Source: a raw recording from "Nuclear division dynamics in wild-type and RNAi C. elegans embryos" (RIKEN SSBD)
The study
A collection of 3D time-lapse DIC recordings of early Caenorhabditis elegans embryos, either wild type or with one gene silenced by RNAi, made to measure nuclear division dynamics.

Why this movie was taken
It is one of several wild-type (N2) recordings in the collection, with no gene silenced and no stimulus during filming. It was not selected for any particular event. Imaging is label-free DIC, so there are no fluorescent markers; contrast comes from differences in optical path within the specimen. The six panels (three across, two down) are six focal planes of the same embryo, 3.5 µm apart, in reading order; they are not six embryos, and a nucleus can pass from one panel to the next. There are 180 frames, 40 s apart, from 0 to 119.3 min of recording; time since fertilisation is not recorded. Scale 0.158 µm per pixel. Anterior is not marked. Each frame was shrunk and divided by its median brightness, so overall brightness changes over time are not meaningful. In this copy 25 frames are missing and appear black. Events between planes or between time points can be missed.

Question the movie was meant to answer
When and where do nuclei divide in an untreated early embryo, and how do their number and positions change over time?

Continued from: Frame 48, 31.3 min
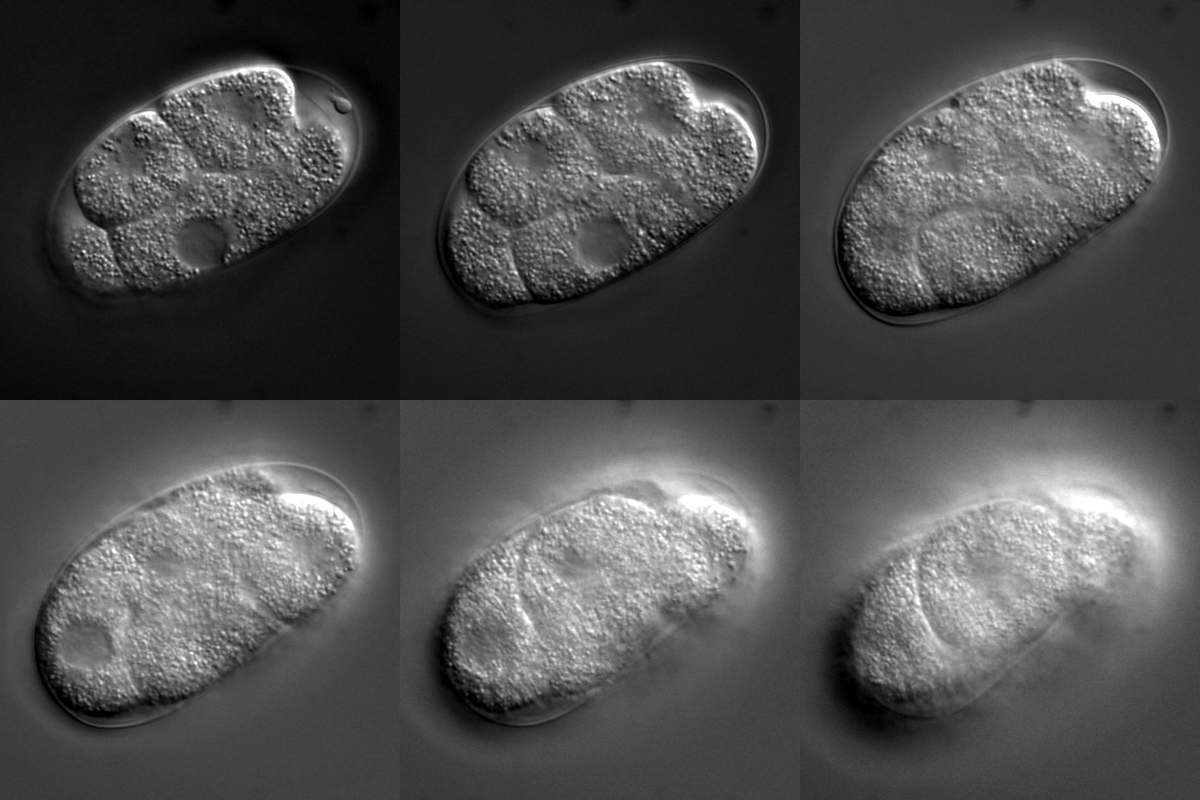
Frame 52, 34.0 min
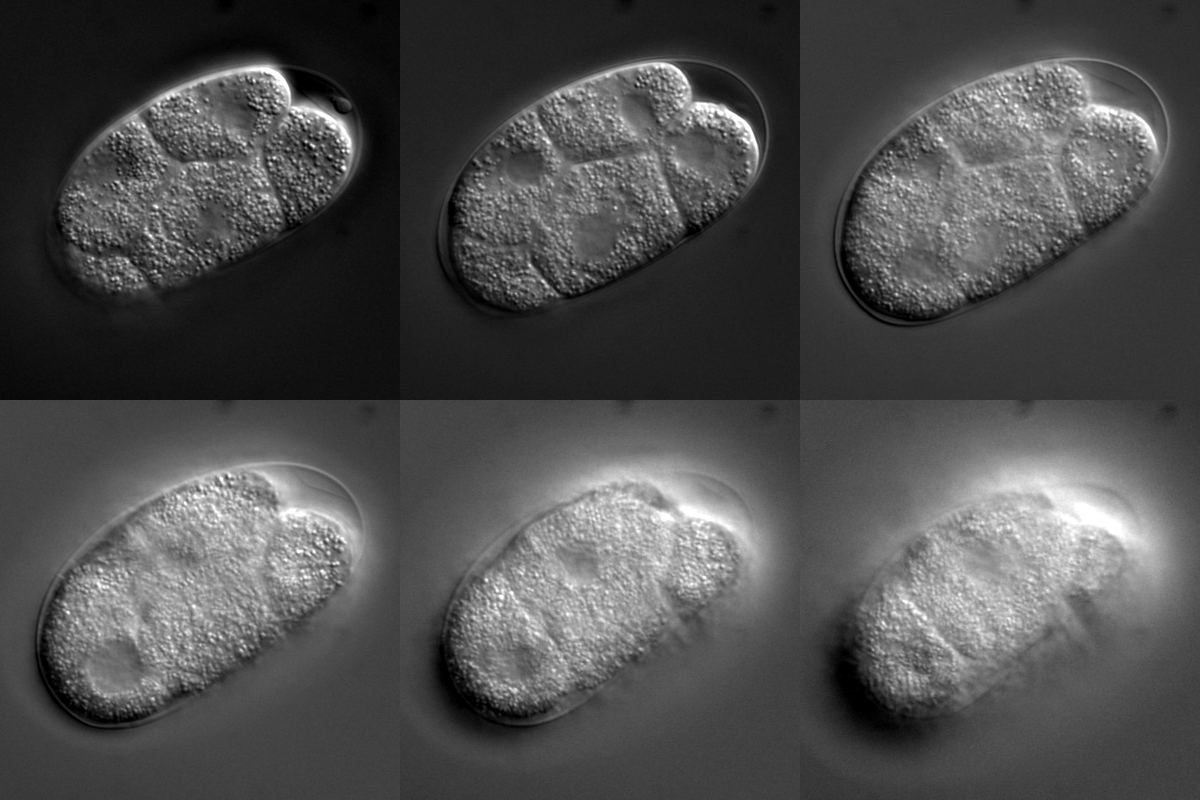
The embryo has reached the six-cell stage: both AB daughters have finished dividing, and EMS is now entering mitosis. Boundaries around the AB granddaughters sharpen by 32.7-33.3 min. By 34.0 min small clear nuclei are re-forming in presumptive ABpr and ABar in the second plane, ABal in the second and third, and ABpl in the fifth. ABpl lies deeper than ABpr and farther anterior, supporting the left-right skew proposed earlier. ABal now also fills the anterior end in the shallow planes, so the left-right offset within the ABa pair is less a simple depth split.

The EMS nucleus keeps a crisp edge through 32.7 min, then becomes paler and irregular, consistent with envelope breakdown a few minutes after the AB cells. EMS also shortens anteriorly into a blockier shape against ABal, probably through mitotic rounding and pressure from its neighbours.

ABpr spreads posteriorly over P2 in the shallow planes, probably relaxing after cytokinesis. P2 still has a distinct nucleus in the fourth plane, so it remains the laggard, as its lineage predicts.

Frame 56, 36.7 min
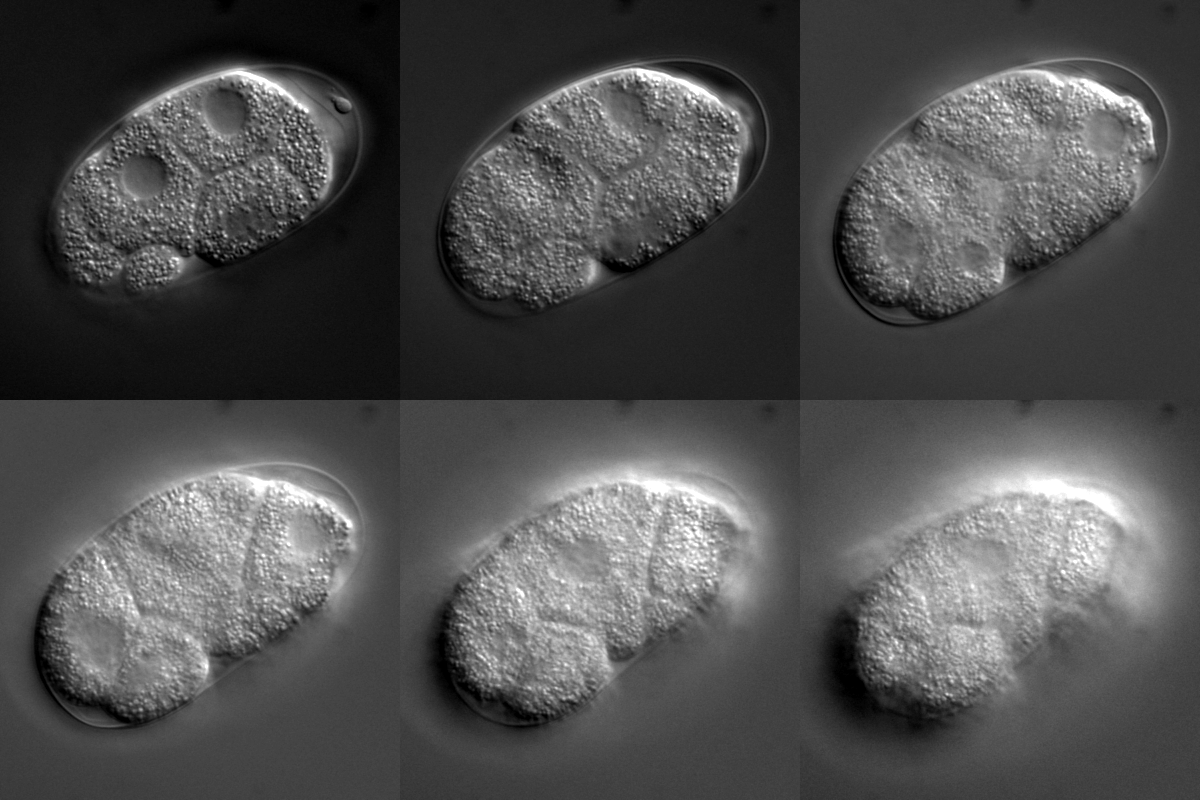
EMS has divided into anterior MS and posterior E, bringing the embryo to seven cells while P2 remains in interphase or prophase. At 34.7 min the granule-poor spindle region of EMS lies obliquely toward the posterior. EMS then lengthens; a ventral furrow opens at 35.3 min in the shallow planes and separates the daughters by 36.0 min. MS takes the shallower position against ABal, whereas E rounds up beside P2 and reaches the deep planes. By 36.7 min both have small re-forming nuclei near the new boundary, MS's softer in the second plane and E's clearer in the third. In other studies, Wnt and Src signals from P2 orient this spindle and make E the endoderm founder (PMC11030239); DIC shows only the geometry.

The nuclei of ABar and ABpr enlarge and move into the first plane, probably by centring, whereas P2's large nucleus stays clearest in the fourth plane and shifts slightly toward the posterior side, so focus drift alone cannot explain the AB change. Its edge softens by 36.7 min, suggesting late prophase.

The anterior cleft left by ABa's division closes over the same minutes, probably as ABal and ABar relax after cytokinesis and adhere.

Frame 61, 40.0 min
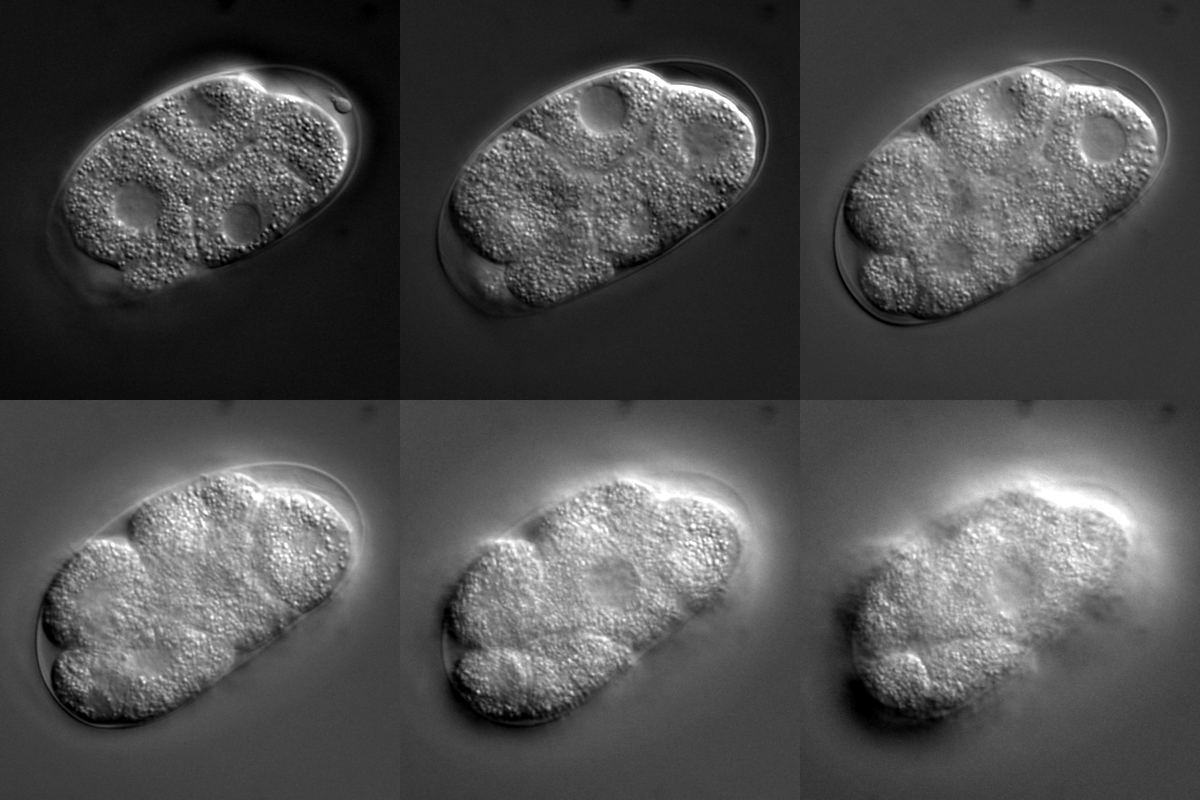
P2 has divided last, bringing the embryo to the eight-cell stage. Its nuclear zone blurs by 37.3 min, and by 38.7 min a posterior notch separates a larger dorsal cell, presumptive C, from a smaller ventral one, presumptive P3, clearest by 40.0 min. P2 thus trails EMS by roughly 3 min. In other studies, MES-1/SRC-1 signalling helps orient P2's division so that P3 forms beside E; the layout here fits that.

MS rebuilds its nucleus, which sharpens and reaches the first plane by 40.0 min. E's remains visible in the third plane, while C shows only a paler zone in the fourth.

All four AB nuclei remain distinct, and ABal's enlarges, so no AB cell has visibly entered mitosis. Dorsal clefts deepen beside ABar and C, probably from early AB rounding and repacking around P2's daughters.

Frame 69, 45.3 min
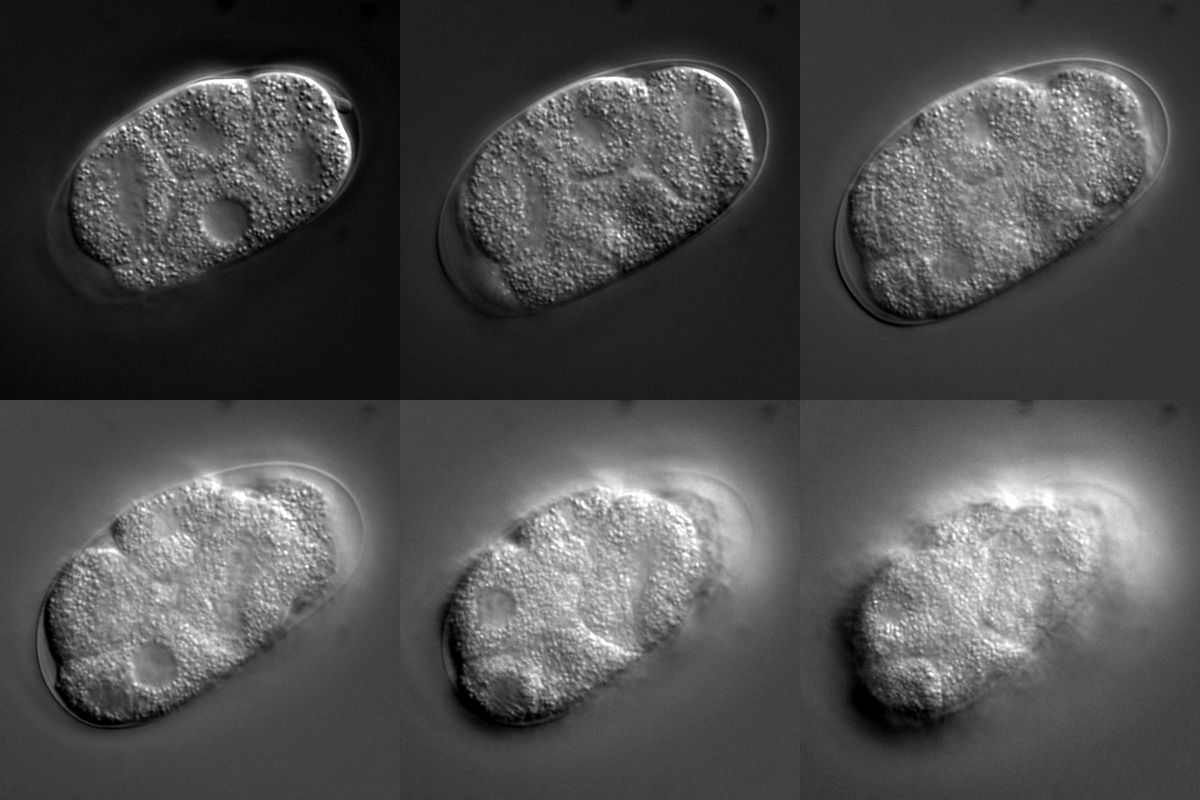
The four AB cells are entering mitosis nearly together, about 14 min after their parents divided, while the P1-derived cells remain in interphase. ABpr and ABal nuclei swell and stay distinct through 42.7 min. By 44.0 min elongated granule-poor zones have replaced them, so their envelopes broke down in between. At 45.3 min these zones lengthen across the embryo's long axis, consistent with late spindles, but no furrow is clear. ABpl shows a similar elongated zone in the fifth plane. ABar's zone stays compact across the first three planes, so its spindle may run more through depth; in other studies, Wnt from C orients it differently from its three cousins.

ABal squares off against the shell and its dorsal notch with ABar deepens, probably as cortical tension and spindle elongation reshape it.

MS and E nuclei enlarge and remain round. C's sharpens in the fifth plane by 44.7 min, completing its post-mitotic rebuilding. The AB lineage thus keeps its faster clock. The still-visible eight cells have not yet become twelve.

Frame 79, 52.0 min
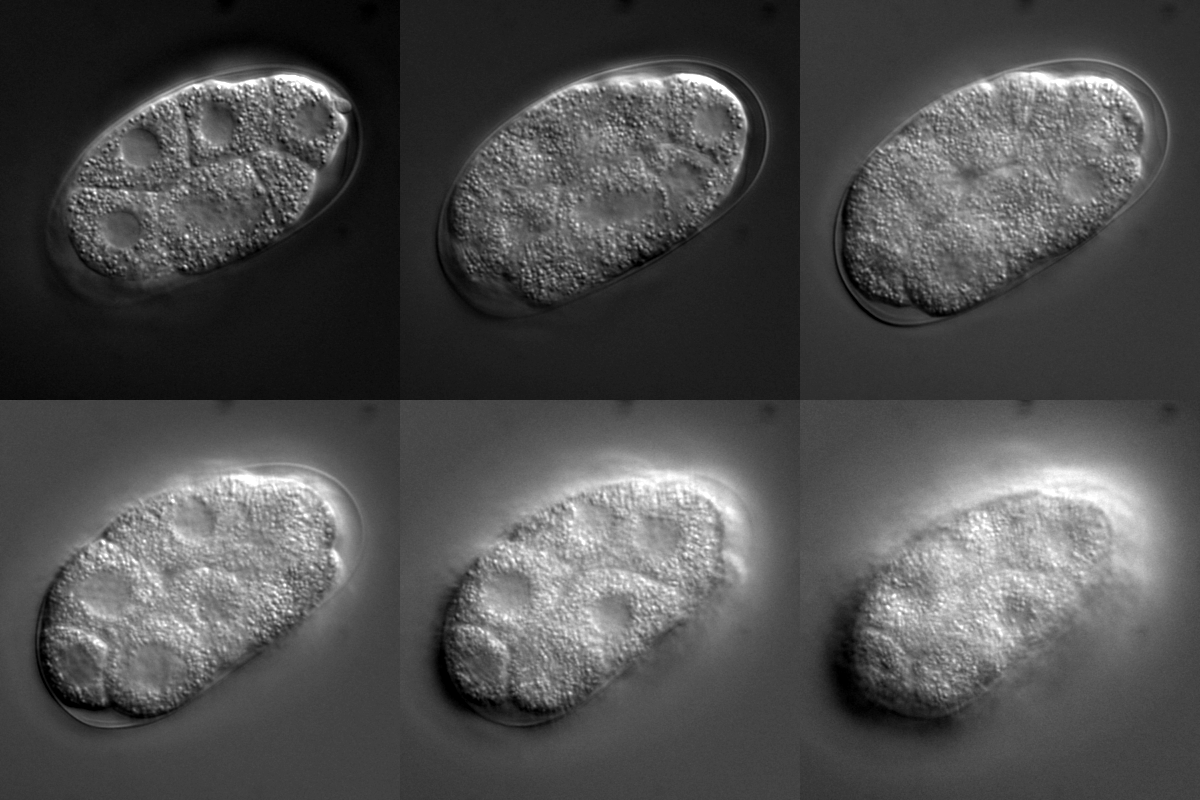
The embryo has passed from eight to twelve cells: the four AB cells divide almost synchronously, and MS then enters mitosis. Furrows appear between 45.3 and 46.7 min, with a deep anterior cleft splitting ABal. Smooth nuclei re-form on both sides of the cleavages by about 48.7-50.0 min and then sharpen, and eight AB-derived nuclei can be assigned, tentatively, across the planes by 52.0 min. ABpr's daughters lie dorsal and ventral to one another.

The rounded daughters then flatten together and the clefts largely close by 52.0 min, probably as cortical tension falls and cadherin contacts spread.

MS keeps a round nucleus through 50.7 min, but by 52.0 min an irregular zone stretched along the long axis replaces it, consistent with envelope breakdown and spindle assembly. E's nucleus also loses definition in the fourth plane, suggesting late prophase or breakdown. C remains clearly nucleated, and P3 stays small and undivided at the posterior end. MS thus enters mitosis about 8 min after the AB cells, consistent with lineage-specific clocks.

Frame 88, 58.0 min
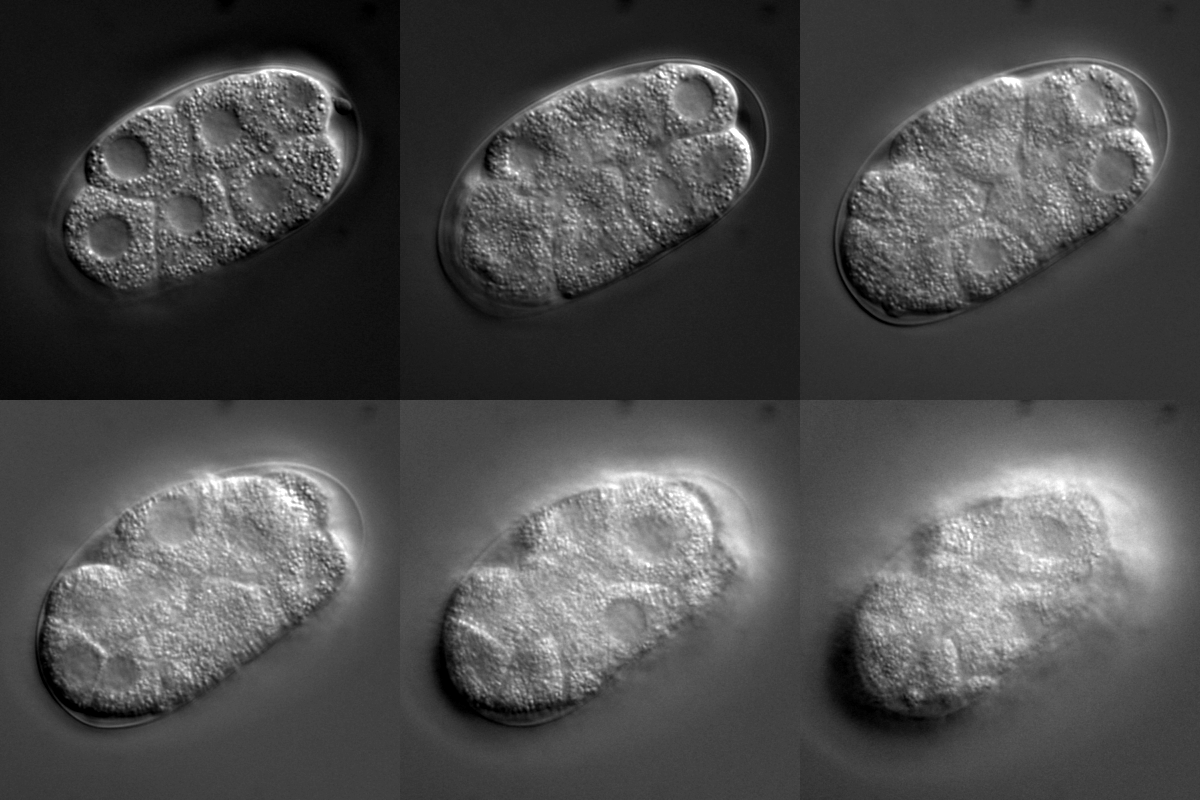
The embryo has reached the 14-cell stage through division of MS and E, and C is now probably in mitosis. At 53.3 min MS's ventral furrow is already deep, and by 54.0 min two lobes are distinct. MSa and MSp have re-forming nuclei by 56.0 min and crisp ones by 58.0 min, while their rounded surfaces flatten and the furrow closes, as in earlier cleavages.

E's clear zone dissolves at 53.3-54.0 min. By 56.0 min a boundary separates presumptive Ea, its nucleus in the third plane, from Ep beside P3 in the fourth. E thus lags MS slightly; other studies link its longer subsequent cycle to endoderm fate and gastrulation.

C's large nuclear zone grows paler through 56.0 min and is lost by 58.0 min, while a dorsal notch deepens where it meets the ABpr daughters, consistent with mitotic rounding or early spindle elongation. P3 remains undivided.

The AB nuclei stay intact. Those at the anterior and dorsal surface enlarge in bulging cells separated by deepening clefts, probably approaching the next AB mitosis.

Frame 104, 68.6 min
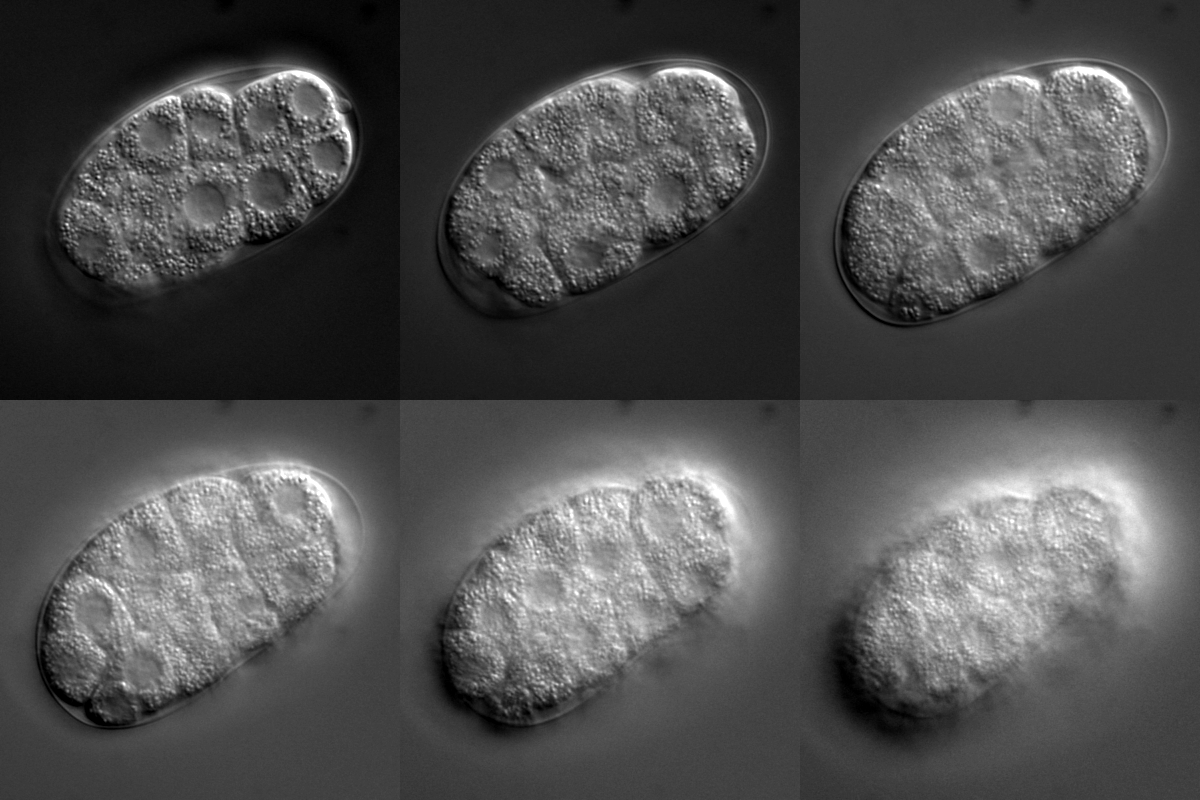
The AB lineage has completed another nearly synchronous division, followed closely by P3, while the MS and E daughters stay in interphase. Surface AB nuclei persist at 60.0 min, and stretched zones suggesting spindles appear at 61.3 min. Furrows cut in between 62.7 and 64.0 min, and pairs of smaller nuclei are crisp by 68.6 min. Eight AB cells have therefore probably become sixteen, though not every division can be followed through depth. AB furrowing recurs about 17 min after the last round, longer than the previous cycle of about 15 min.

MSa and MSp keep round nuclei that enlarge throughout, so their AB neighbours' mitosis does not trigger their own. Ea's nucleus also persists beside the ventral surface, with no clear internalisation yet.

C probably divides around 59–61 min: its dorsal cleft peaks near 60.0 min, when a smaller cell with its own outline already stands in the fourth and fifth planes, and a nucleus re-forms there from 62.0 min. P3's nucleus lasts to 62.0 min and is lost by 63.3 min. At 64.6-65.3 min clefts set off a small cell at the posterior-ventral tip, presumptive P4, from a larger rounded one above it, presumptive D. The embryo therefore holds about 24 cells.

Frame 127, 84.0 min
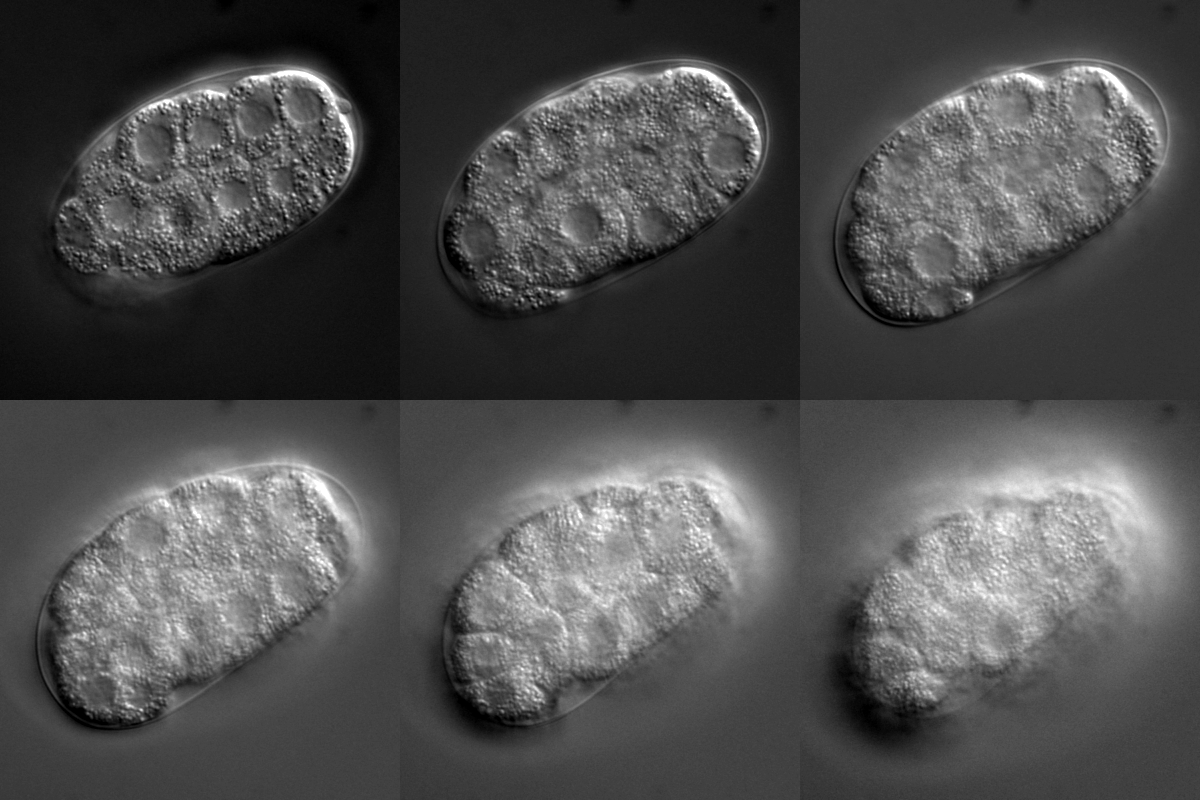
The MS lineage and at least one C daughter have divided while the surface AB cells remain in a longer interphase, and E internalisation is probably starting. MSa and MSp keep large nuclei through 71.3 min. By 74.0 min a deep ventral cleft opens in the shallow planes, and by 76.0-78.6 min smaller nuclei occupy this region, consistent with four MS granddaughters and a cycle of about 20 min. The cleft then closes as the rounded cells relax and spread.

Ea and Ep keep large nuclei but come to lie roughly 2-3 µm farther from the ventral surface by 82-84 min than at 69-73 min. Beneath Ep, the small presumptive P4 slides anteriorly along the shell, and by 84.0 min a granular cell with a free edge reaches under the E nuclei. In other studies, apical myosin contraction draws in Ea and Ep while MS, AB and P4 cells extend over them (PMC3583717); tilt or repacking could contribute here.

The large nucleus of a presumptive C daughter in the fourth plane fades by 81.3 min. A stretched clear zone follows at 82.7 min, and new boundaries cross the posterior-dorsal cell group by 84.0 min, so it divides about 23 min after C. One or more deep AB nuclei also soften, but most shallow AB nuclei stay crisp.

